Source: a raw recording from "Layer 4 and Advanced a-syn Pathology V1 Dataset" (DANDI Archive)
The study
Alpha-synuclein preformed fibrils, which seed Lewy-like aggregates, were injected into mouse primary visual cortex (V1). Neuronal calcium was then imaged in vivo, in layer 4 at 3-6 months and in Thy1-jRGECO1a mice at an advanced stage, from 11 months.

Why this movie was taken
It is one of many runs collected to follow V1 activity; nobody chose it for what it shows. Live Thy1-jRGECO1a mouse 1214, 11 months after injection; the file does not say whether it got fibrils or was a control. Two-photon imaging of jRGECO1a, a red calcium indicator in excitatory neurons that brightens when they fire; it does not label aggregates. The run is labelled DG, read as drifting gratings; stimulus times are not stored. Left: fluorescence, fixed contrast. Right: the same field as dF/F above each pixel's 30th percentile in this clip, black 0% to white +74%; fine speckle is noise, embossed edges are tissue motion. The clip is 59.6 s from a longer run (raw frames 228-827 of 1500, 10 Hz), 4 averaged per frame (0.4 s), rigidly aligned and smoothed in time and space, so brief or weak events are blurred. Scale not recorded; the picture may be rotated or mirrored.

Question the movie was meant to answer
Which parts of this V1 field, if any, change in calcium signal during a visual stimulation run, when, and how strongly?

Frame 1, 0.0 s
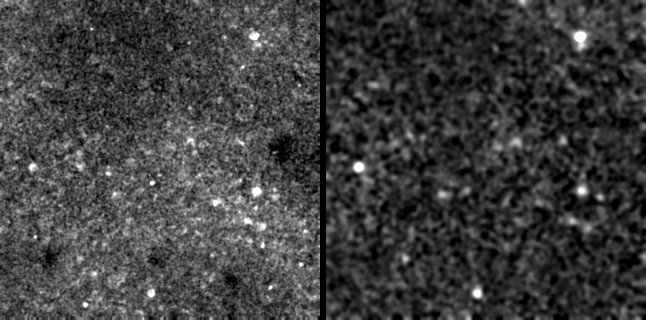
This is a patch of living mouse V1 in which excitatory neurons carry jRGECO1a. When a neuron fires, calcium enters through voltage-gated channels, binds the indicator and brightens it; the signal then decays more slowly than the spikes, as pumps and exchangers clear the calcium. In healthy V1, many excitatory cells respond selectively to a grating's orientation and direction, so drifting gratings should recruit different small subsets in turn. The study asks whether advanced alpha-synuclein pathology alters this activity, but this animal's group is unknown and aggregates are unlabelled.

At this moment strong activity is sparse. Four compact sites, probably somata or thick dendrites cut by the optical plane, stand clearly above their own baselines: one near the left edge, one low in the field, and two on the right, the lower of these weaker. Between them the neuropil, a mesh of fine dendrites and axons, is weakly raised across the field, about a tenth above its usual level in this clip, as broad synaptic input would produce. Several other bright puncta have no matching dF/F rise, so they are steadily bright rather than newly active. Indicator trapped in lysosomes is the likeliest source, since jRGECO1a forms bright, unresponsive lysosomal puncta in V1 neurons [PMC4846379] and also accumulates there in Thy1-jRGECO1a mice [PMC6181368]; age-related autofluorescent pigment could add to it. The dark patches are probably blood vessels, which lack indicator. Since the clip opens mid-run, these cells may already have been active beforehand, and no stimulus can be assigned to them.

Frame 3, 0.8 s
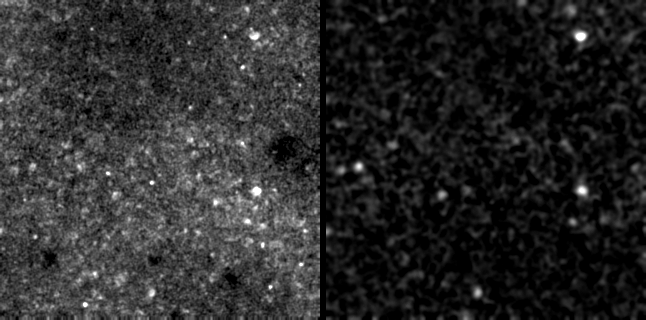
Two of the active cells are now clearing calcium while two others hold theirs, so these neurons are not following one shared time course. The cell near the left edge and the one low in the field lose part of their dF/F and also dim in fluorescence. In other Thy1-jRGECO1a mice the signal halves within about 0.2 s of the last visual response [PMC6181368], so a partial fall over 0.8 s suggests that firing slowed rather than stopped outright. The upper-right site stays at or near the display ceiling, so a modest decline there could be hidden. The lower-right site remains bright, probably through continued firing or a later burst.

The tissue between cells also darkens in dF/F, so the neuropil is settling as shared input wanes. Part of the lost speckle reflects smoothing at the clip's start. No strong new responder appears, and without stimulus times this decline cannot be tied to a grating ending.

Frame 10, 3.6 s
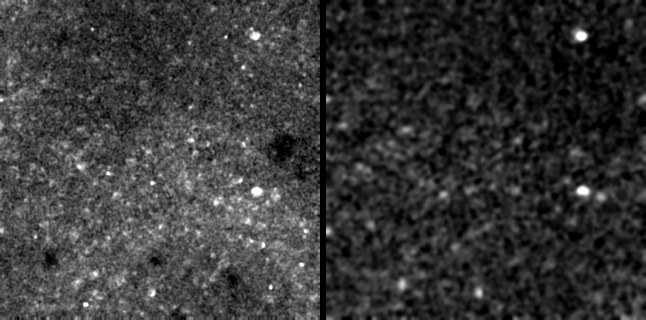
The network is passing activity between small groups of neurons rather than switching on as a whole. The lower-right cell sags slightly until about 1.6 s, then climbs to the display ceiling by about 2.0 s and stays there, with matching brightening in fluorescence. This fits a renewed burst adding calcium faster than it is cleared. A weaker site just beside it comes on by 1.6 s and persists, perhaps a neighbouring cell or a process of the same neuron.

Elsewhere, the left-edge cell finishes its decay by about 2.8 s, the low cell rallies around 1.6-2.4 s before fading, and a low-left cell shows a moderate rise that peaks near 2.8 s. One new site low in the field emerges at 3.2-3.6 s. Such staggered turnover would suit differently tuned cells, but spontaneous firing would look similar.

By 3.6 s the neuropil is slightly raised, mainly left and centre, probably from shared synaptic input. The upper-right site stays saturated, so its firing cannot be followed.

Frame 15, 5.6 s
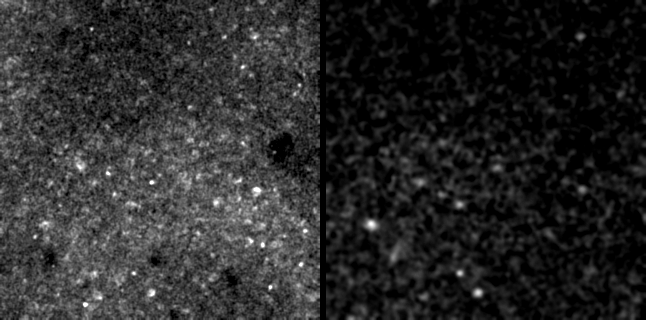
A brief, loosely synchronous wave of activity passes through part of the network, then gives way to a different small set. At 4.0-4.4 s several sites left of centre and in the middle brighten together above raised neuropil, as shared synaptic input would produce, and most fade by 5.2 s. The left-edge cell has a second, smaller burst in the same wave. The low cell that was active at the start, and never fully quiet since, climbs back to the ceiling by 4.4 s and starts falling only at 5.6 s. The low-left cell, moderately active since about 2 s, fires a stronger burst that peaks near 5.2 s; a faint elongated signal near it may be a dendrite.

Both strong right-hand cells finally leave the ceiling, falling to less than half of it between 4.8 and 5.6 s, probably because firing stopped and calcium was cleared. Neuropil darkens over the same period. The different timing of the other cells argues against movement as the cause. A single wave cannot be tied to a grating change.

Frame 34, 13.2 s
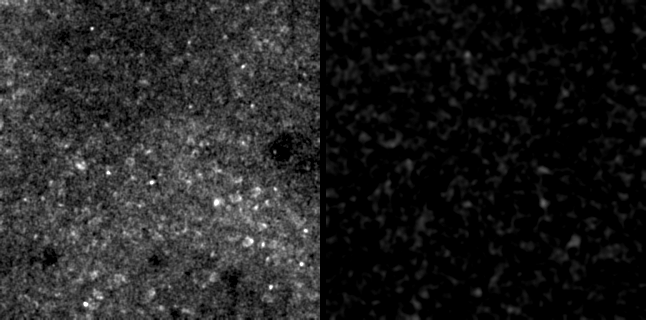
The network first falls nearly silent, then resumes handing activity between small groups of neurons before quieting again. By 6.8 s the low-left cell and the low pair have lost their dF/F and the neuropil has settled, consistent with firing stopping and calcium being cleared.

One of the low cells is strongly active again at 8.0 s, so it produces separate bursts rather than one long decay. A pair right of centre joins it; by 9.6 s other sites have replaced them, and at 10.8 s a low-left cluster stands out where weaker signal appeared at 6.8 s.

The neuropil rises weakly near 8.0 s and again, more broadly, at 12.0 s, without strong somatic responses the second time. With the wave at 4.0 s, that makes three rises about 4 s apart. Broad synaptic input recurring with a stimulus could do this, though three events are few, and a faint streak may be a dendrite. The 12.0 s rise is gone by 13.2 s. Ring-shaped somata, their nuclei darker, are visible then; weak arcs in dF/F along them need not mean firing.

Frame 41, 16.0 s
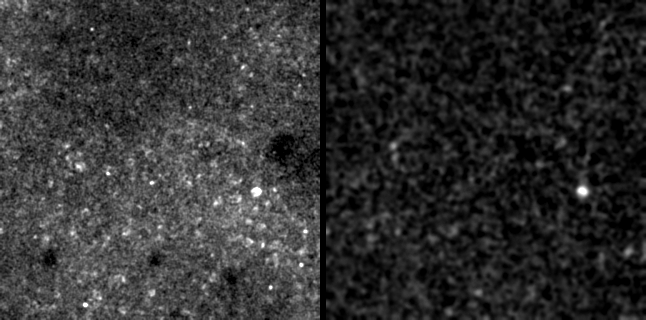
A small group of neurons fires nearly together, then a different cell takes over. From the quiet at 13.2 s, scattered cells on the right, low in the field and to the left start brightening by 13.6 s. A second low cell, to one side of the one that burst at 8.0 s, and two right-hand neighbours are strong at 14.0-14.4 s, while a lower-right cell peaks first and is already fading. Matching fluorescence rises and staggered peaks favour separate calcium transients over movement. Shared input probably recruits them, with each cell's burst length shaping its decay.

By 15.2 s the right-hand pair has largely faded, whereas the second low cell falls more slowly and is weak by 15.6 s. A cell near the right edge is active at 15.2-15.6 s, then weakens. Another, lying between the former pair, reaches the ceiling by 15.6 s and stays there at 16.0 s; it is the strong lower-right cell of the opening seconds. This small neighbourhood therefore contains cells with different timing. They could differ in tuning, but spontaneous bursts fit equally well. The neuropil rises weakly again at 16.0 s, 4 s after its previous rise, which continues the spacing seen since 4.0 s and makes a repeating input more likely.

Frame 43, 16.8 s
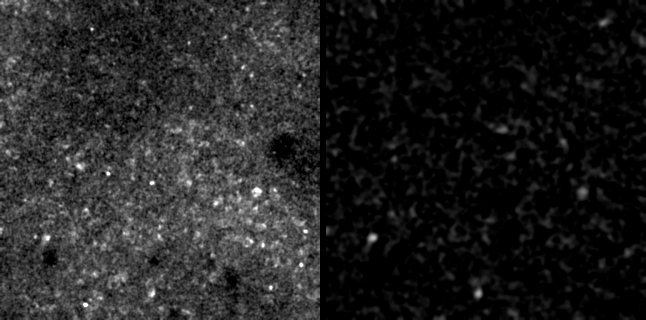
Activity passes to other neurons again as the dominant right-hand cell goes quiet. That cell drops well below the ceiling by 16.4 s and fades further by 16.8 s, fitting calcium clearance once its burst slows or stops. Over the same 0.4 s a low-left cell switches on and the low cell that burst at 8.0 s, a neighbour of the one that has just faded, becomes active again. Both brighten in fluorescence and hold through 16.8 s, so each is probably firing a fresh burst. A short tail beside the low-left cell may be a dendrite sharing its calcium rise. A weaker site at the upper right also appears, while a pair left of centre peaks by 16.4 s and largely fades.

The weak neuropil rise of 16.0 s is gone, so the shared input has probably waned. The opposite changes in separate cells argue against movement as the main cause.

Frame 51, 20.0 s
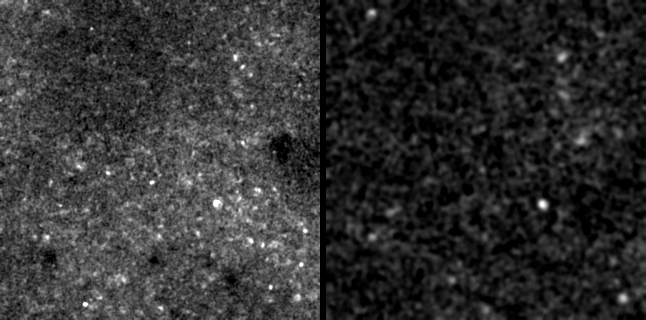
The network falls nearly silent, then re-engages with one dominant neuron and a broad, weak rise around it. The low-left and low cells, both active at 16.8 s, lose most of their dF/F by 17.2 s and are near baseline by 18.0 s, so their bursts probably ended and calcium was cleared. Weak sites return on the right by 18.4-18.8 s. A cell right of centre, only faintly raised at 18.8 s, reaches the ceiling by 19.6 s and stays strong at 20.0 s. It was also one of the pair active at 8.0 s. Its matching fluorescence rise fits a burst that loads calcium faster than it is removed.

Weaker sites appear near the lower-right corner and in the upper field on both sides; the upper two strengthen by 20.0 s while some neighbours fade. The neuropil rises almost everywhere from 19.2 s and peaks at 20.0 s, the fifth such rise at about 4 s spacing since 4.0 s. Shared synaptic input driven by a repeating grating would do this. In mouse V1, neuropil responds to moving gratings more reliably than single cells do [PMC5519560]. Tissue detail stays about as sharp as before, so a focus shift is unlikely to be the main cause, although the diffuse patch beside the large vessel is weak evidence for firing.

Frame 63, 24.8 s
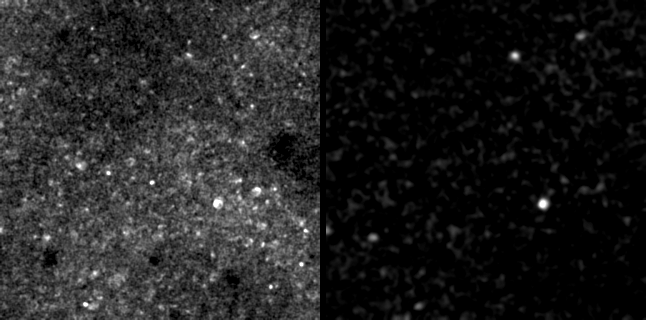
One neuron fires two separate bursts, with other small groups active between them. The dominant cell right of centre drops from the display ceiling to near baseline by 20.8 s and dims in fluorescence, so its firing probably stopped and calcium was cleared quickly. It stays quiet until a clear rise at 24.0 s, then reaches the ceiling again by 24.4-24.8 s. This return after almost 5 s could suit a repeating stimulus, but two bursts cannot establish a rhythm for the cell.

In the gap, a pair near the right edge and the low-left cell are active at 20.8 s, then fade; other right-hand cells take over at 22.4 s, one persisting at 23.2 s. By 24.8 s an upper cell, faint at 24.0 s, is strong and the low-left cell has returned.

The neuropil rises weakly at 24.0 s, keeping the 4 s spacing, and also at 22.4 s, which does not fit it unless each cycle has two phases, such as onset and offset. It is very dark at 24.8 s, when tissue detail is no blurrier than before, so waning synaptic input is the simpler reading.

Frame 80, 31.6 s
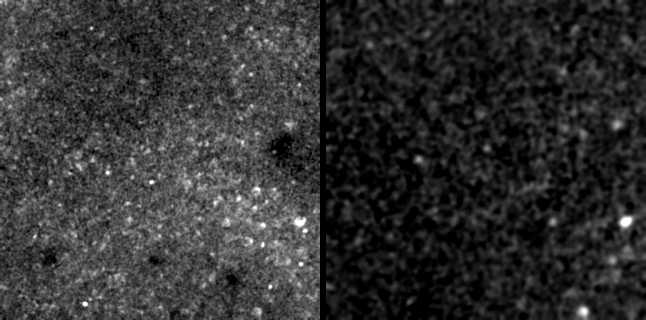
The network keeps passing activity between small groups of neurons, with broad, weak rises in between. The cell right of centre falls from the ceiling but still holds a moderate signal at 26.0 s and a trace at 27.2 s. That is slower than its previous fall, so it probably kept firing at a lower rate. Its right-hand neighbour rises as it fades, peaking strongly by 27.2 s, when an upper-left cell is also active. The neighbour fades by 28.0 s, while the right-of-centre cell fires again, peaking at 28.4 s and ending by 29.2 s. A small pair low in the field and a cell near the right edge are active at 28.8-29.2 s, and a cell left of centre, on since 28 s, peaks at 30.4 s. By 31.6 s a different right-edge cell reaches the ceiling and one in the lower-right field is strong, both matched in fluorescence.

The neuropil rise at 28.0 s and a new one building at 31.6 s extend the roughly 4 s spacing seen since 4.0 s; only the rise at 22.4 s falls outside it. A repeating stimulus driving shared input explains this best. Screen light leaking into the detector would lift the vessel interiors as much as the tissue, but they rise far less.

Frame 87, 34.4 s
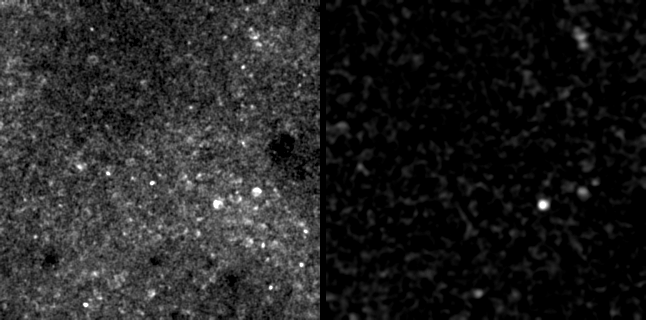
Activity moves from the right edge to a group of cells spread across the field, then narrows to one dominant neuron. The right-edge cell stays at the ceiling through 32.0 s, falls to about half by 32.4 s and is nearly gone by 32.8 s. jRGECO1a clears fast enough in Thy1 mice for this, with half-decays of 0.11-0.18 s [PMC6181368], so its firing probably just stopped.

As it fades, several right-hand cells rise. One, the lower-right cell of the opening seconds, strengthens to a peak near 33.2 s, with a faint streak above it that may be a dendrite. An upper-right pair builds from 32.4 s, its second member clear by 33.6 s, when a cell in the lower-left corner is also strong. These fade at different rates while the right-of-centre cell that burst at 19.6, 24.8 and 28.4 s, only weak at 33.6 s, reaches the ceiling by 34.0 s and holds it, so it is probably firing again.

The diffuse rise peaks at 32.0 s, again 4 s after the last, then the neuropil becomes very dark by 34.4 s, much as at 24.8 s. Waning shared input fits, since the tissue detail does not change enough to suggest a large refocus.

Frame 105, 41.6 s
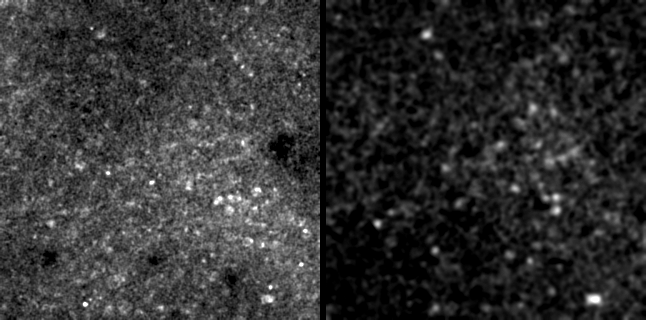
One neuron sustains a long burst, the network then falls nearly silent, and a broad group of cells is recruited at once. The right-of-centre cell is still near the ceiling at 37.2 s, about 3 s after reaching it, so it probably kept firing; it is moderate at 38.0 s and at baseline by 39.2 s as calcium is cleared. The same cell cleared within about 1 s after 19.6 s, so its burst length varies. Meanwhile an upper-right cell is active at 35.6 and 38.0 s, and another right-hand cell at 36.8 s. The neuropil rises at 36.0 s and faintly near 39.6-40.0 s, keeping the 4 s spacing.

After near silence at 40.4-40.8 s, a lower-right cell reaches the ceiling by 41.6 s, with upper-left, low-left and clustered right-of-centre sites above raised neuropil. This rise comes off the 4 s beat, is uneven across the field and coincides with a loss of tissue detail, so movement, perhaps of the animal, probably contributes to it. Arousal could add real input. The lower-right cell's matching fluorescence rise is firmer evidence of firing.

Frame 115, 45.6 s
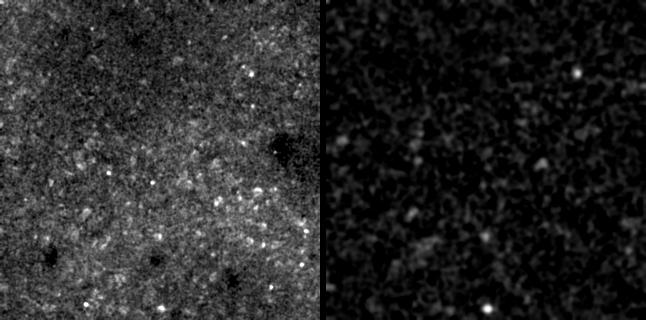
The network swaps one set of active neurons for another, then thins to a few cells. The lower-right cell holds the ceiling through 42.4 s, weakens at 42.8 s and is gone by 43.6 s, fitting calcium clearance after its burst. By 43.6 s a left-of-centre cell is strong, along with several low-field sites. The former decays to a trace by 44.8-45.2 s, whereas a weaker low-central cell remains visible to 45.6 s, probably through further spikes. Along the bottom, three different sites succeed one another: one at 43.6 s, one at 44.4-44.8 s and a third at 45.6 s, each matched in fluorescence. An upper-right cell, faint at 44.8 s, joins the last.

At 42.4-42.8 s the neuropil is raised in the upper left but very dark low on the left. Regional synaptic input is possible, but tissue detail is still altered, so a tilt or focus shift probably exaggerates this pattern and perhaps some of the 43.6 s recruitment. A more even rise then peaks at 44.0 s, back on the 4 s spacing of the earlier ones, and fades by 45.6 s. The spacing has therefore survived the extra rise at 41.6-42.4 s, as an external, repeating drive would.

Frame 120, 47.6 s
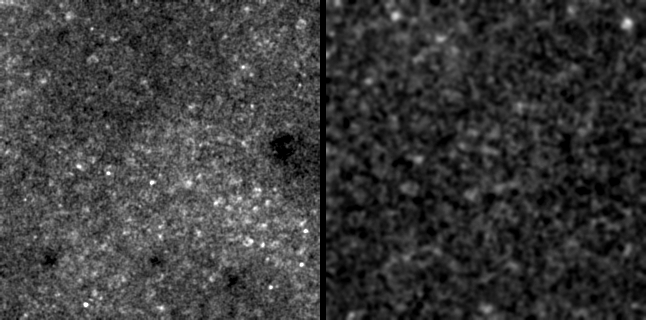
The network falls almost silent, then re-engages with a broad, weak rise and a few upper-field cells. The cell at the bottom edge drops from the display ceiling by 46.0 s and is only a trace by 46.8 s, while the upper-right cell fades by 46.4 s; both dim in fluorescence, as expected when bursts end and calcium is cleared. A left-edge site outlasts the upper-right cell slightly, and by 46.8 s hardly any cell stands out.

The neuropil starts rising at 47.2 s and is raised almost everywhere by 47.6 s, most in the upper field. This follows the 44.0 s peak by nearly 4 s, as the next cycle of a repeating input would. Two cells near the upper corners switch on with it, both much brighter in fluorescence, and a small site left of centre, never quite silent, strengthens. Shared synaptic input could recruit them together. The upper-right one now shows as a bright ring around a dark nucleus, which is how a filled soma with indicator excluded from its nucleus should look when its calcium rises. A slight plane shift cannot be excluded, but tissue detail is no blurrier than during the silence just before.

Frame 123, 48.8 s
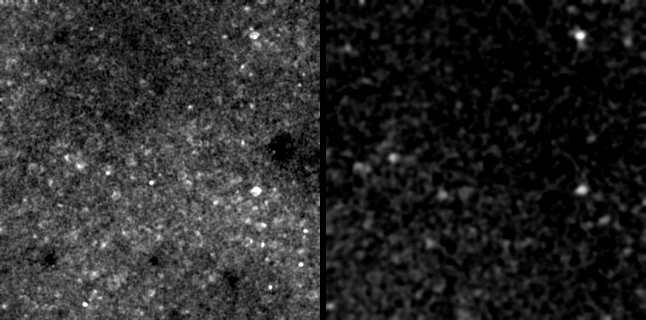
Activity passes from the two upper-corner cells to a different pair, as the broad neuropil rise collapses. The corner cells hold through 48.0 s, fall to less than half by 48.4 s and are nearly gone by 48.8 s. Brief bursts followed by calcium clearance explain this well, since jRGECO1a decays within a few tenths of a second.

At 48.4 s another upper-right cell and a cell to the right of centre begin to rise; by 48.8 s the first is at or near the display ceiling and the second is strong. Both brighten in fluorescence while their surroundings dim, the pattern expected of calcium entry during firing. They are the same two right-hand cells that were strong in the first 5 s of the clip. A short tail below the upper cell may be a dendrite sharing its rise. Weaker sites left of centre are also active.

The neuropil peaks at 48.0 s, 4 s after its last peak on the beat, then darkens, most in the upper and right-hand field. Shared input has probably waned; its uneven fall could also include a little tilt.

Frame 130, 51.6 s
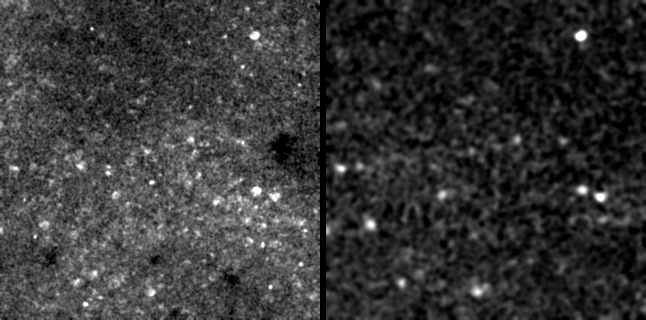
The network is replaying, in much the same order, the activity seen in the first seconds of the clip. The upper-right cell again stays at the display ceiling, now for about 3 s, including after the surroundings brighten. This makes a refocus an unlikely main cause of its response and favours repeated spikes renewing its calcium.

Around it, the left-edge cell of 0.0 s peaks again at 49.6 s and is down to about half by 50.8 s. The immediate neighbour of the other right-hand cell is faint at 49.6 s but strong by 50.4 s and holds, while that cell weakens and then rallies by 51.2-51.6 s. The low-left cell climbs steadily from 50.4 s, followed by low-field sites and a left-edge site last clearly active near 4.5 s, each brighter in fluorescence. All these cells fired about 48 s earlier. Twelve 4 s periods make 48 s, so a repeated stretch of the grating sequence would produce this, although a returning brain state cannot be excluded from one repeat.

The neuropil rises from 51.2 s, after several of these onsets. Shared synaptic input is probable, but wavy streaks left of centre indicate some tissue motion.

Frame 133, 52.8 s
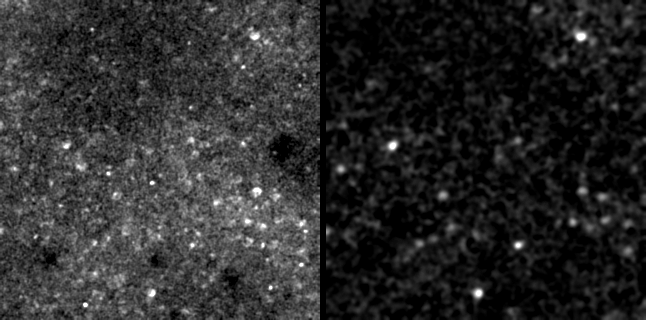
The network hands its activity from one set of neurons to another while the upper-right cell keeps up its long burst. That cell is still at or near the ceiling about 4 s after reaching it, with fluorescence only a few per cent below its peak, so it is probably still spiking.

The low-left cell loses half its signal by 52.0 s and is gone by 52.4 s, and the right-hand pair and left-edge site fade more gradually, as expected when bursts end at different times and calcium is cleared. Meanwhile a lower-central cell appears at 52.0 s and peaks at 52.4 s, a cell left of centre switches on by 52.4 s and reaches the ceiling at 52.8 s, and the low cell strengthens. The last two also fired at 4.0-5 s, about 48 s earlier, so the replay of the opening sequence continues; the lower-central cell did not, so the match is incomplete. All three brighten in fluorescence as the neuropil darkens, favouring fresh firing.

A faint oblique row of spots low on the left may be a dendrite. The neuropil peaks near 52.0 s, again on the 4 s spacing, then dims unevenly, which may partly reflect tilt.

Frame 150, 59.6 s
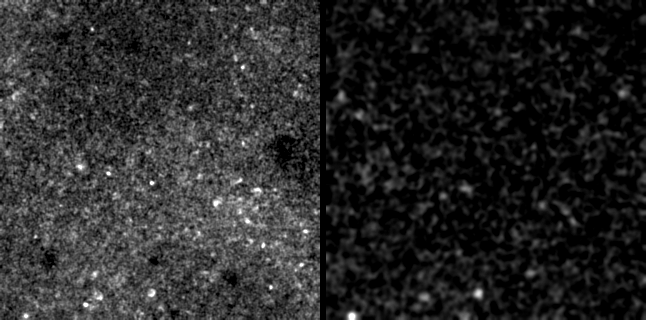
The network falls nearly silent, then passes activity through a small right-of-centre neighbourhood before ending with cells low in the field. The low cell peaks at 53.2-53.6 s and fades by 54.8 s. The upper-right cell leaves the ceiling after 53.2 s but is still about 60% of it at 54.0 s, ending its burst only by 55.2 s. The left-of-centre and lower-central cells have lost their signals by 54.0 s as calcium is cleared. A low-left cell and a loose cluster right of centre are active at 54.0-54.8 s, but by 55.2 s almost nothing stands out.

A right-of-centre pair is active at 56.0 s, the same two cells that fired together near 8 s. By 57.2 s one has reached the ceiling while its partner has faded, so the two probably fire separate bursts. A right-hand neighbour joins as the stronger cell weakens at 58.4 s, and all are faint by 59.6 s, when the low cell is active again and a bottom-left cell holds near the ceiling. Its position at the field border makes movement a possible contributor.

The neuropil is very dark at 55.2 and 57.2 s but slightly raised at 56.0 s, on the 4 s spacing kept through most of the clip. That rhythm, and the return of the opening ensemble after 48 s, favour visual drive for at least part of this activity. No particular grating, tuning or effect of pathology can be assigned.

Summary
Excitatory neurons in this V1 field admit calcium when they fire, which brightens jRGECO1a; pumps and exchangers then clear it, so each burst appears as a rise and slower fall. Strong activity was sparse and kept changing membership. Four sites were active at 0.0 s and a loosely synchronous group followed at 4.0-4.4 s. The field was almost silent near 6.8, 13.2, 40.8, 46.8 and 55.2 s, with small groups re-engaging after each lull. One right-of-centre cell dominated repeatedly, near 19.6, 24.8, 34-37 and 57.2 s. Others dominated at 31.6 s (right edge) and 41.6 s (lower right). From 48.4 to 54 s many cells of the first 6 s fired again in nearly the same order. Throughout, the neuropil rose weakly about every 4 s, with a few extra rises; the uneven one near 42 s probably includes movement.

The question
Mostly yes. Calcium signal changes strongly at scattered compact sites, probably somata or thick dendrites, especially right of centre, along the low field and near the right edge. The strongest reach or exceed the +74% display limit, so their true peaks are unknown. The frames at 0.0, 31.6 and 59.6 s show strong sites with matching fluorescence; 13.2 s shows the quiet state. The neuropil changes by only about 5-15%, but its rises keep to a 4.0 s cycle across the clip. The same 4 s cycle appears in three other grating-labelled clips, one from this mouse and two from other mice, and is not phase-locked in two spontaneous-run clips. Vessel interiors rise much less than the tissue, against simple screen-light leak, and tissue detail stays similar, against focus as the main cause. Visually driven input is therefore the likeliest explanation, though small stimulus-locked movement is not excluded. Without stimulus times, no grating or tuning can be assigned. One animal of unknown group says nothing about the effect of alpha-synuclein.

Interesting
1. The opening ensemble returned after about 48.5 s: thirteen sites were active both times and largely kept their order. Twelve 4 s periods make 48 s, so a repeated part of the grating sequence is likely; a returning brain state or imaging plane could contribute. Confidence is high that the cells recur, moderate for the cause. Test: align the full run to the stimulus log.

2. Right-of-centre neighbours often burst at different times (14-16, 32-34 and 56-58 s). They could differ in tuning, as neighbours in mouse V1 often do [PMC5078743], or fire spontaneously. Confidence is moderate for separate timing, low for cause. Test: segment the cells, correct for movement and neuropil, and align traces to repeated gratings.

3. Burst length varies within one neuron: the right-of-centre cell fell from the ceiling to near baseline by 20.8 s but stayed near it for over 3 s from 34.0 s. As jRGECO1a halves within 0.2 s in Thy1 mice [PMC6181368], sustained spiking is more likely than slow clearance. Confidence is high that durations differ, moderate on mechanism. Test: simultaneous electrophysiology in fibril and control mice.

4. Several puncta stay bright from 0.0 to 59.6 s without dF/F rises. Indicator trapped in lysosomes, known for jRGECO1a [PMC4846379], is likeliest; lipofuscin or unhealthy calcium-loaded cells are alternatives. Confidence is high that they persist, moderate on identity. Test: spectral imaging, then LAMP-1 and phospho-synuclein staining in the same tissue.

